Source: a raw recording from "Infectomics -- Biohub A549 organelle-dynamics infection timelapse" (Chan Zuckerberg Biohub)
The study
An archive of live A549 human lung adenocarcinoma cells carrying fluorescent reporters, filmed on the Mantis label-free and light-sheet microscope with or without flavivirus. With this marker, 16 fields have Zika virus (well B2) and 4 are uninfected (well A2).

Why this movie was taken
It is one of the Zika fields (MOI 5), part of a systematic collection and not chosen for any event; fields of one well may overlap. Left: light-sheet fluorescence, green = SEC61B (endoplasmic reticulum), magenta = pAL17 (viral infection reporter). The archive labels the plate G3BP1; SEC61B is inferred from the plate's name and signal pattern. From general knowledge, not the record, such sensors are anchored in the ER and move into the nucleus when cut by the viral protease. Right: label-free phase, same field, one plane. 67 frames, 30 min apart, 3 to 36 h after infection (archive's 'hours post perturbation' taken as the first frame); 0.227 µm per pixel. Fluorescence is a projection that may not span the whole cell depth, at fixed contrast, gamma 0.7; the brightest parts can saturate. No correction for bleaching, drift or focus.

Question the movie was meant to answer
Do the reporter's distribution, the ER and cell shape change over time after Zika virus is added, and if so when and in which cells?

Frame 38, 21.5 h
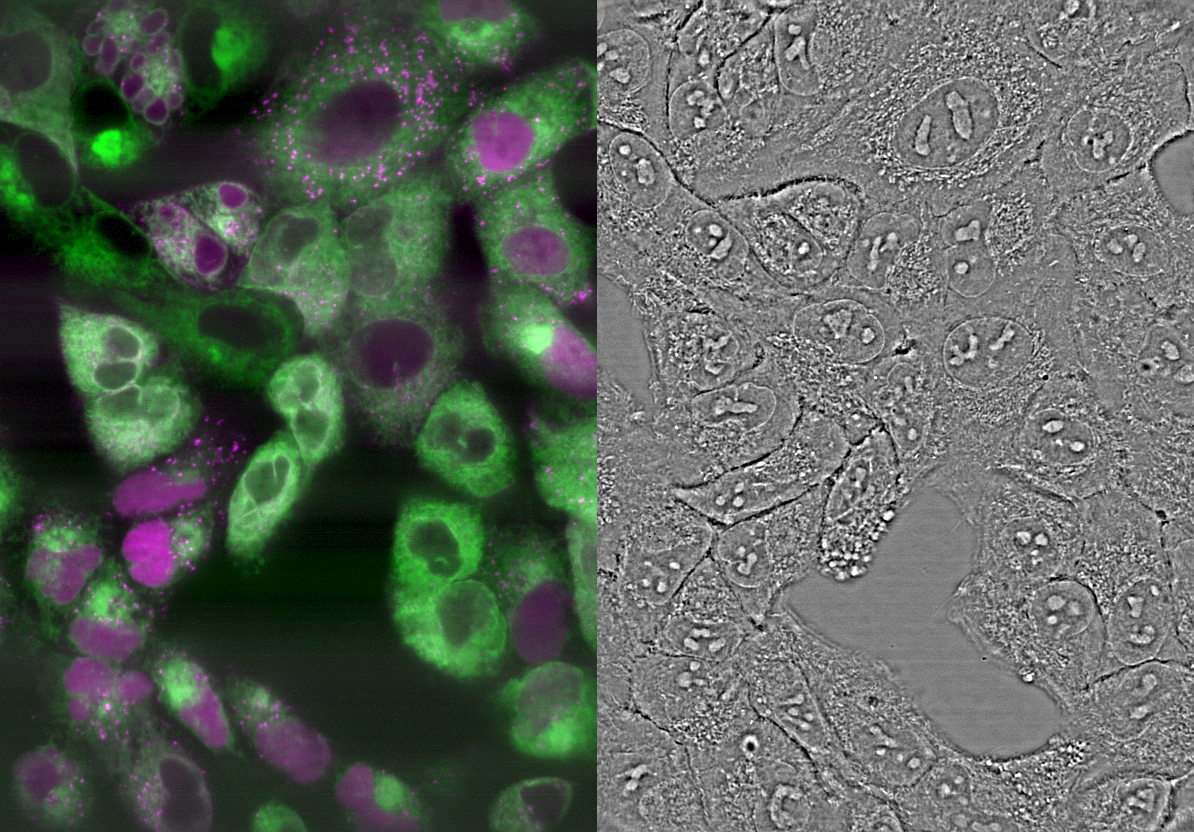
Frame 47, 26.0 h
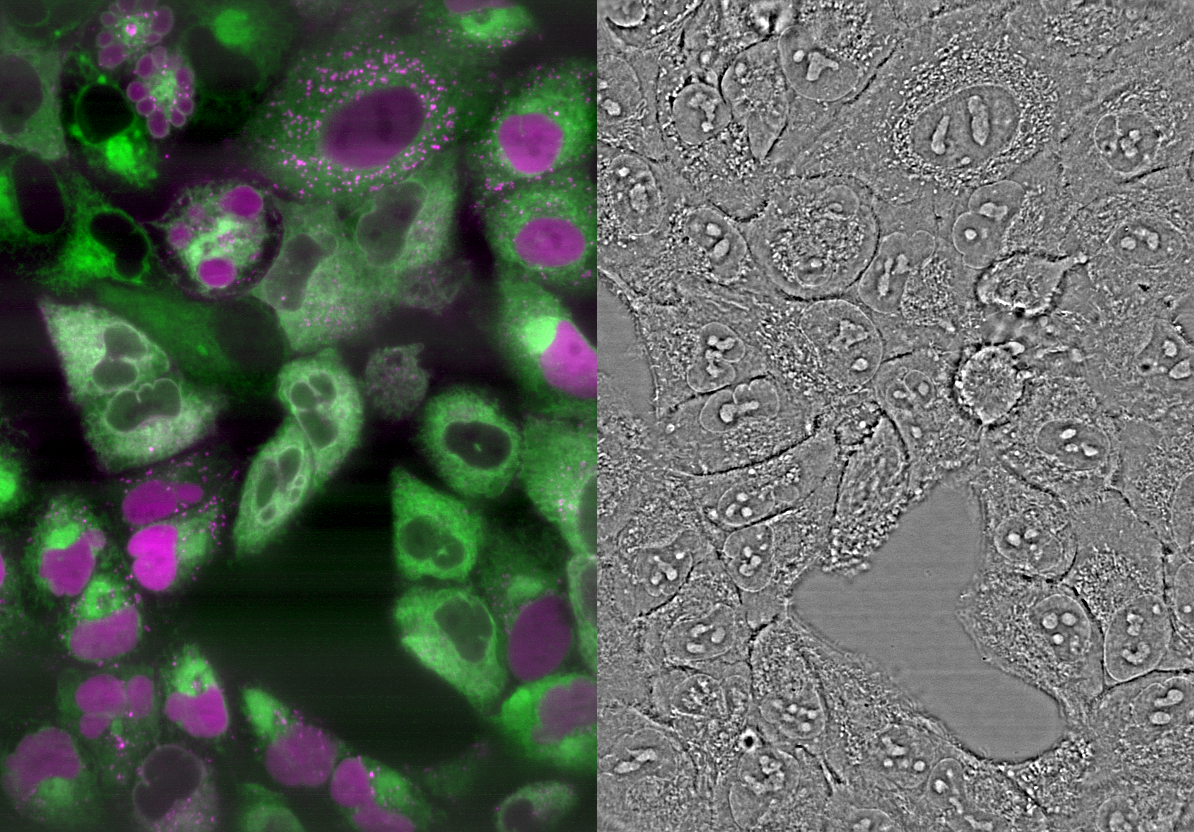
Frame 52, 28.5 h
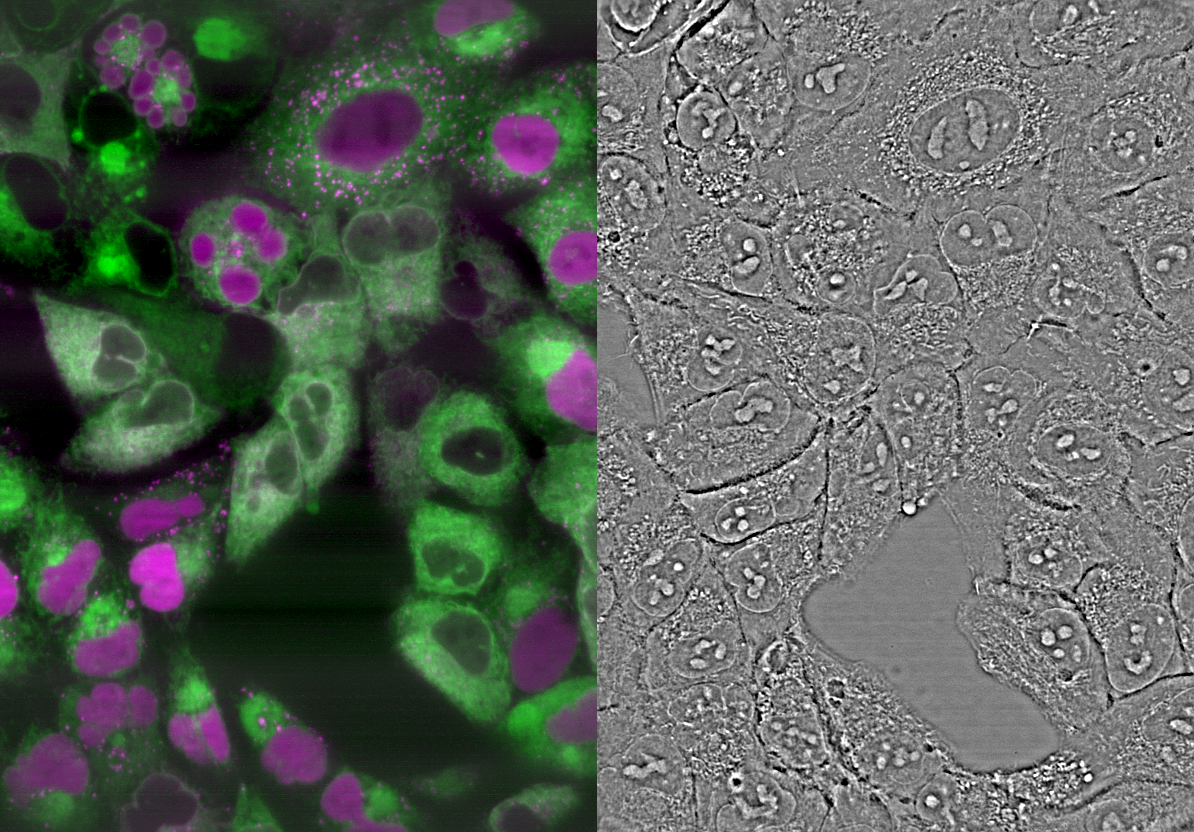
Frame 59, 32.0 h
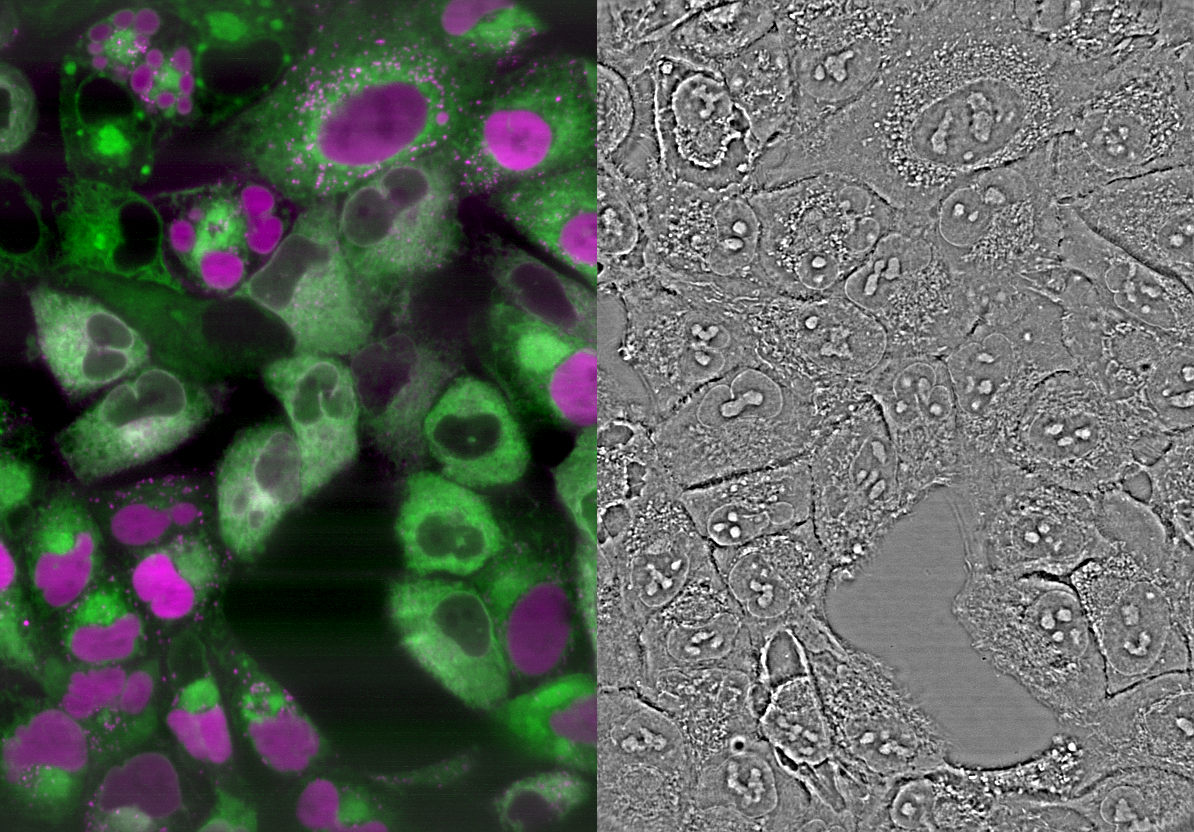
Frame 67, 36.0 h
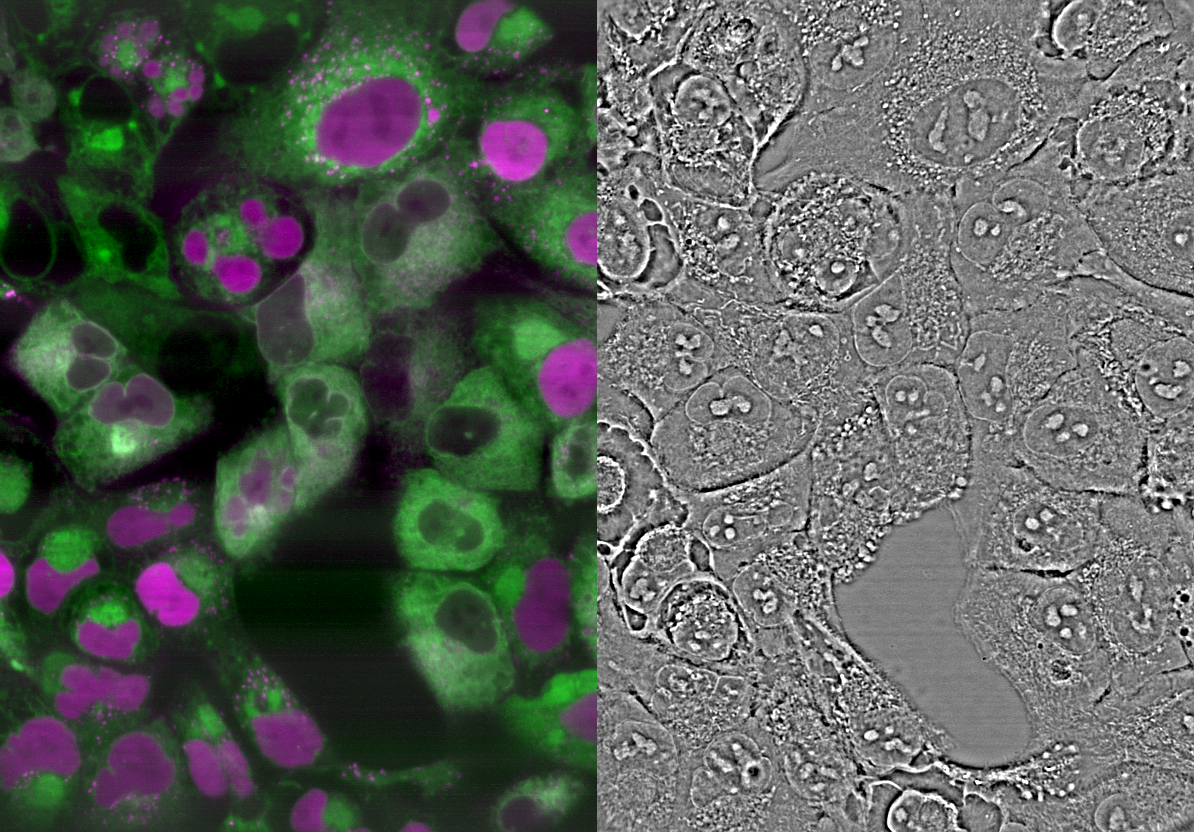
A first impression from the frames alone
ER condenses before the nucleus fills, and the condensed state then relaxes. In the gap sister, SEC61B gathers beside the nucleus from about 30 h, nuclear pAL17 becomes visible near 32 h, and the focus softens after 34 h. In the mid-left sister, a very compact mass is present by 33 h, the nucleus fills from about 34 h, and the mass looks broken or notched at 36 h. Both nuclei started nearly empty and neither cell entered mitosis, so the order is unusually readable. The frames show the order. My inference is that compaction is a short phase around the onset of protease activity, not a stable end state. The alternatives are that the reporter lags behind protease because it must be cleaved and imported, or that the mass moves out of the projection.

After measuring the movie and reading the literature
ER clump outlasts sensor entry in Zika cells
In 17 of 17 chosen Zika-infected cells a lump of endoplasmic reticulum beside the nucleus was still visible when filming ended, although it loosened or shrank in some, and whether it formed before or after the infection sensor entered the nucleus depended on how onset was measured.

The tests this claim most needs could not be run: viral protein staining, full z-stacks and filming past 36 h. The order test that could be run gave conflicting answers.

Flaviviruses rebuild the endoplasmic reticulum into a compartment where they copy their genome. Here an ER marker and a reporter expected to enter the nucleus after viral cleavage (general knowledge, not the record) are filmed together.

Of the two named cells, one shows the order clearly. In the mid-left lower sister SEC61B becomes compact at 32-32.5 h and nuclear reporter rises from 33.5 h. In the gap sister the nucleus is already brightening at 29.5-30.5 h and its lead is 0.5-2.5 h depending on measure. The mid-left mass gains a notch but keeps its contrast and area; the gap mass does soften, with surrounding ER steady.

I added 15 cells from four Zika movies. By breakpoint fit, focus came first in 6 of 17, together in 3, nucleus first in 8; by strict first departure 4, 3 and 5 of 12. Fixed thresholds instead favour ER first, 11 of 17 and 13 of 16. Because a slow nuclear ramp is compared with a fast ER step, thresholds lean that way; I call the order unsettled, neither shown nor refuted.

The short-phase idea fits poorly. A mass remains visible at the last frame in 17 of 17, and contrast stays at or above 0.60 of maximum in 12 of 17. Against a perfectly stable end state, 5 of 17 drop to 0.39-0.59, shrinking or spreading into a larger, dimmer domain. These cells were chosen for having a focus, so no population rate follows.

Late large masses number 6-14 per Zika field and 0-1 in two uninfected fields. The detector is not specific early, when both conditions score 15-28. All Zika fields share one well.

The projection may omit depth, so softening, notch and ring could be movement; saturation clips the mid-left peak but does not create the mass, which unsaturated reporter also shows.

The nearest paper opened, PMC8699624, describes Zika's compact, mostly toroidal juxtanuclear ER viroplasm as the mature state. Live convergence of ER into such compartments (PMC10754076) and parallel rise of nuclear reporter and perinuclear ER in dengue (PMC9640912) are also reported.

Seen: late, infection-associated ER masses that outlast nuclear entry. Inferred: that they are replication compartments and that the notch is an opening ring. Left as new: only the per-cell lag and lifetime, which these data do not settle.

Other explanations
1) Compaction is a short phase around protease onset (first reader). For: gap sister softens; 5 of 17 lose 40% or more of contrast; threshold timing is mostly ER-first. Against: a mass remains in 17 of 17, with 9-18.5 h above half-rise in 13. As a short phase about 0.08; as slow loosening or enlargement in a subset, about 0.4.

2) Reporter lag: cleavage, import and build-up are slow, so an already active infection shows its ER focus first. Fits the focus-first cells and the threshold bias. About 0.5 as a contributor; untested.

3) Projection or reshaping: the projection may omit depth, and movement of a mass could mimic softening, notch or ring. Quite possible for the gap sister, whose nuclear lobes shift (about 0.4). It is unlikely to create the compact masses themselves.

4) Display saturation or bleaching. Saturation clips the mid-left peak; unsaturated pAL17 still shows the mass. The gap sister's steady regional median argues against bleaching. Some contrast loss elsewhere could be signal decline: not tested per cell. About 0.1.

5) Ordinary perinuclear ER crowding. Against: 0 and 1 large late masses in two uninfected movies. For: the detector is not specific early. At 6.5 h uninfected movies have 22 and 15 masses and Zika movies 21-28, which then fall to 6-14; with a looser peak test 10 of 38 and 2 of 47 uninfected peaks stay high from 17.5 h to 36 h. About 0.07 for the late masses.

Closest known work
NEAREST: PMC8699624 (opened in passages). Same: Zika condenses ER into one compact juxtanuclear viroplasm, toroidal in 60% and spherical in 19% of infected cells at 24 h, with a bean-shaped nucleus; called mature. Differs: SNB19 cells, mainly fixed, no protease reporter.

PMC10754076 (opened in passages). Same: live ER imaging of Zika cells; clusters converge into perinuclear main compartments, rising from 16 h with viral RNA, in >80% of cells at 32 h. Differs: HeLa, no protease reporter, no per-cell order.

PMC9640912 (opened in passages and from Figure 7 onward). Same: live ER marker plus NLS reporter freed by flavivirus protease; nuclear signal from about 8 h correlates with perinuclear ER intensity. Differs: dengue, U2OS; correlation, not onset lag or focus lifetime.

PMC13517270 (opened in passages). Same: toroidal juxtanuclear compartment; NS3 alone makes a similar structure and its protease-site mutant does too. Differs: plasmid expression, no time order.

PMC7708840, PMC8435300: abstracts only; dense central ER and viral factories in Zika cells.

LEFT AS NEW: only the per-cell lag between ER focus and reporter entry and the focus lifetime, neither settled here.

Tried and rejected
Seeded nuclear segmentation lost both lower sisters. Peak/median ratio in backtracked cells was contaminated by background; replaced by difference-of-Gaussians contrast. A fixed region beside the nucleus missed moving masses, so persistence was remeasured by following the focus; this lowered cell 69 (followed to 36 h instead of 27 h) to 0.60 and confirmed losses in 12, 42, 46, 47 and 55. My earlier view that only 46, 47 and the gap sister fade, and that mixed order refutes the reader, was too strong: two of four onset measures favour ER first. Cell 16 was dropped from timing because tracking failed early. Cells 4, 13, 19, 26, 29, 44, 50, 58, 62, 74, 75 and 77 were not quantified because of track jumps, edges, early filling or no clear focus.

